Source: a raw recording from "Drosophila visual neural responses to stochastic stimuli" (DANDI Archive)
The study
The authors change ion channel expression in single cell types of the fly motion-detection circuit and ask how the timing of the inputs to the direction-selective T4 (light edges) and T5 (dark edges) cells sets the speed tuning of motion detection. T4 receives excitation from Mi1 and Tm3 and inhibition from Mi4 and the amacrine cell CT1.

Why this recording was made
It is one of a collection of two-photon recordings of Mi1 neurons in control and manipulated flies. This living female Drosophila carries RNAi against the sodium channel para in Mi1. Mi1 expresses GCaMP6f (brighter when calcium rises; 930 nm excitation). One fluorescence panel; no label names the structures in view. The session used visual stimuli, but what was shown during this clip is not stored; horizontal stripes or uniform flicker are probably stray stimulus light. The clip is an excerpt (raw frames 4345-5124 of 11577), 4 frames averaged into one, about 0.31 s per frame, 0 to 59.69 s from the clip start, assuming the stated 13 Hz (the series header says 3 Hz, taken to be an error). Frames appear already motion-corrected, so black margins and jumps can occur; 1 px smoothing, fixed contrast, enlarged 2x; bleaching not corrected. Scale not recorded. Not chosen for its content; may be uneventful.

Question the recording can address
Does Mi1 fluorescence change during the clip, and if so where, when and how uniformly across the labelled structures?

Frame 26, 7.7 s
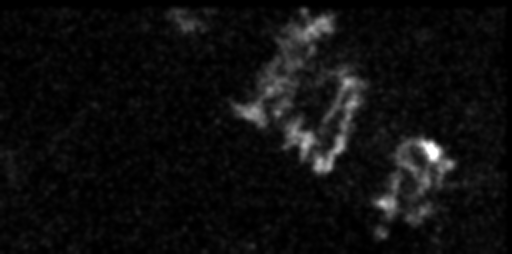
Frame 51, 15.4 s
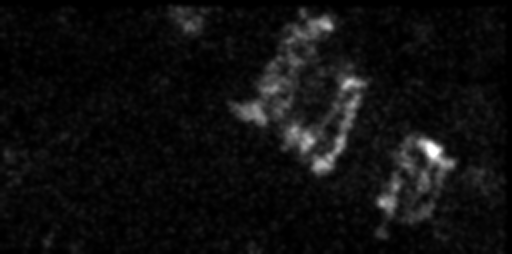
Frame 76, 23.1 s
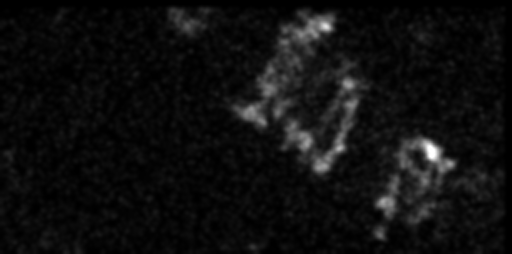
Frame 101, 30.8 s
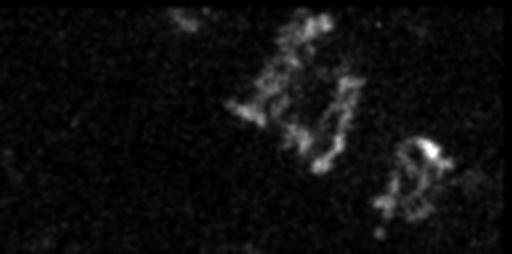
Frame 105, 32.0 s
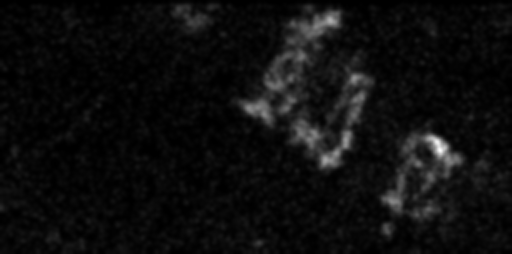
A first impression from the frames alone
Two deep, reversible dips suggest Mi1 keeps a high tonic calcium level that can be switched down. The smaller group dims by about 40% twice (about 3.7-5.8 s and 38.5-41.8 s). Each time it recovers within one or two seconds, its branches dim in proportion and keep their pattern, and the far half of the larger group stays nearly level. If this is calcium, a large share of the resting fluorescence depends on calcium, so this Mi1 arbor is tonically active and mainly shows falls. Graded neurons inhibited when light dims can do this. Tonic calcium persisting in a para RNAi fly would mean sodium current is not essential for it, if the knockdown works. A focal change limited to this group remains possible.

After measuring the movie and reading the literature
One fly neuron arbor dims twice and recovers
In one recording of a living fly's visual system, one of three separately behaving clumps of Mi1 nerve branches lost about a third of its calcium-sensor brightness twice and recovered within about two seconds while the others hardly changed; this fits a normally active cell being briefly turned down, as already known for this cell type, but the cause was not tested.

What is missing comes first: no calcium-independent label, z record, stimulus times or proof of knockdown exists here, so cause and the para argument are untested.

Mi1 is a graded, one-per-column neuron of the fly medulla that is inhibited by L1 when light falls. The first reader saw a small Mi1 arbor dim twice and proposed a high tonic calcium level that can be switched down.

The dimming is real: two dips in one of three separately behaving units of one clip. Total light from the small group fell 33% and 32% below the preceding level while both parts of the larger group changed by 2% or less. The second dip deepened over about 3 s and reached 0.93 of the clip median within 0.7 s; phase-randomised versions of the trace rarely reach such a sustained low (p = 0.001). The first dip fell from a high and lies only about 18% below the median.

Frame-wide artefacts fail, and the signal does not follow shift. The pattern is kept within the null, though it matches slightly less well than most windows, and bead and neurites lost more than tip (35-42% against 29%). Movement beside the 32 s dip is flagged by the same test, but that does not prove sensitivity to a smooth axial shift, which remains the main rival. Averaging, excerpting or clipping could not produce a loss confined to one group; averaging does blur its timing.

Parts of the small group correlate at about 0.7-0.8 (the dot less), the near part of the larger group forms another unit (0.74-0.81), and the far part is almost flat. Clustering nevertheless merged the first two; their overall correlation is 0.17. That each is one column is inferred.

The interpretation holds in part. If the signal is calcium, about a third of pre-dip fluorescence depended on it. 'Mainly shows falls' holds for this arbor alone: skew is -0.86, but +0.81 in its neighbour, and 0 of 30 ROIs in five other movies are dip-dominated, including 0 of 13 in the other para flies. All 30 do fall at least 20% below a running median, controls included, between larger rises.

Tonic Mi1 calcium that falls with inhibition is already in print: L1 stimulation lowers Mi1 calcium in layers 8-10, with earlier GCaMP6f evidence cited (PMC6079023). What remains new is one unprompted example in one fly. The source paper could not be opened. This is a sound observation of probably ordinary Mi1 physiology, with low novelty.

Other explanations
1. Axial movement or tilt affecting mostly S (about 17%). For: S lies at one side of the field; no red channel or z record; loss is unequal between parts (28-42%, dot aside); dip patterns match slightly less well than most windows (only 12-15% of windows lower). Against: r stays within the null; near R changed by 2%; residual lateral shift at most 0.4 px; frames 104 and 106, beside the short 32 s dip, do lose pattern match in S (z -2.8, -5.1), R (-1.1, -3.0) and L (-3.6, -1.6), so in-plane motion or blur is detectable. That control does not prove sensitivity to a smooth z-shift.
2. Ordinary two-way fluctuation read as dips. Applies to dip 1, which falls from a high. Dip 2 is less likely as such (p = 0.001). It concerns wording more than cause.
3. Laser power, gain, bleaching, stray light: rejected as cause, since neighbours in the same frames are level and the dips reverse; the slow decline is probably bleaching.
4. Saturation: affects the spot only and makes its dip look shallower.
5. Processing: see tried_and_rejected; cannot explain a loss confined to S.
6. Tonic calcium independent of para: not testable here.

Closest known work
Nearest: PMC6079023 (opened passages). Optogenetic excitation of L1 hyperpolarises Mi1 and lowers its calcium in layers M8-10; it cites earlier GCaMP6f work in which Mi1 calcium falls below resting, and says this requires calcium channels partly active at rest. Same: Mi1, two-photon, reversible calcium below rest, hence a tonic level. Differs: imposed L1 stimulation, no para RNAi, ROI averages. Left as new: only an unprompted example in one arbor of one para-RNAi fly, with level neighbours.
PMC8891015 (opened passages): Mi1 membrane potential positively correlated with luminance under white noise. Voltage, not calcium; no para manipulation.
PMC13643278 (opened passages): Para in T4/T5 axons with window current; nothing on Mi1 in the passages read.

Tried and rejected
Gain, laser or stray light: neighbours and background level. Lateral motion: no correlation with shift; residual at most 0.4 px.
Processing of the raw data: there is no projection (single plane). Averaging 4 raw frames (0.31 s) blurs onset and recovery, so dip 1's one-frame partial recovery is not resolved, but it cannot remove a third of the light from one group for 3-10 frames. Excerpting 780 of 11577 raw frames limits the count and hides whether dips recur or follow the stimulus. Fixed contrast clips the spot. Prior motion correction is lateral and cannot restore axial loss.
Third small dip at 32 s: adjacent frames lose pattern match, so treated as motion-affected. Sharpness index printed as 0.0 by rounding; not used. Unsupervised clustering merged S and R at 3, 5 and 8 clusters, which goes against their being separate; the 8-cluster map, direct traces and second principal component suggest they differ (a check gives S and near R different colours only for 3 or more further splits, so I rely on the traces and S-R correlation 0.17). Seeded ROIs failed in control 3173 at first and were fixed with local contrast. In that count, 2 of 5 main-clip ROIs, both in S, fell at least 20% with negative skew, and only 1 passed the strict level-neighbour rule, which counts the other S ROI and a low R as neighbours.

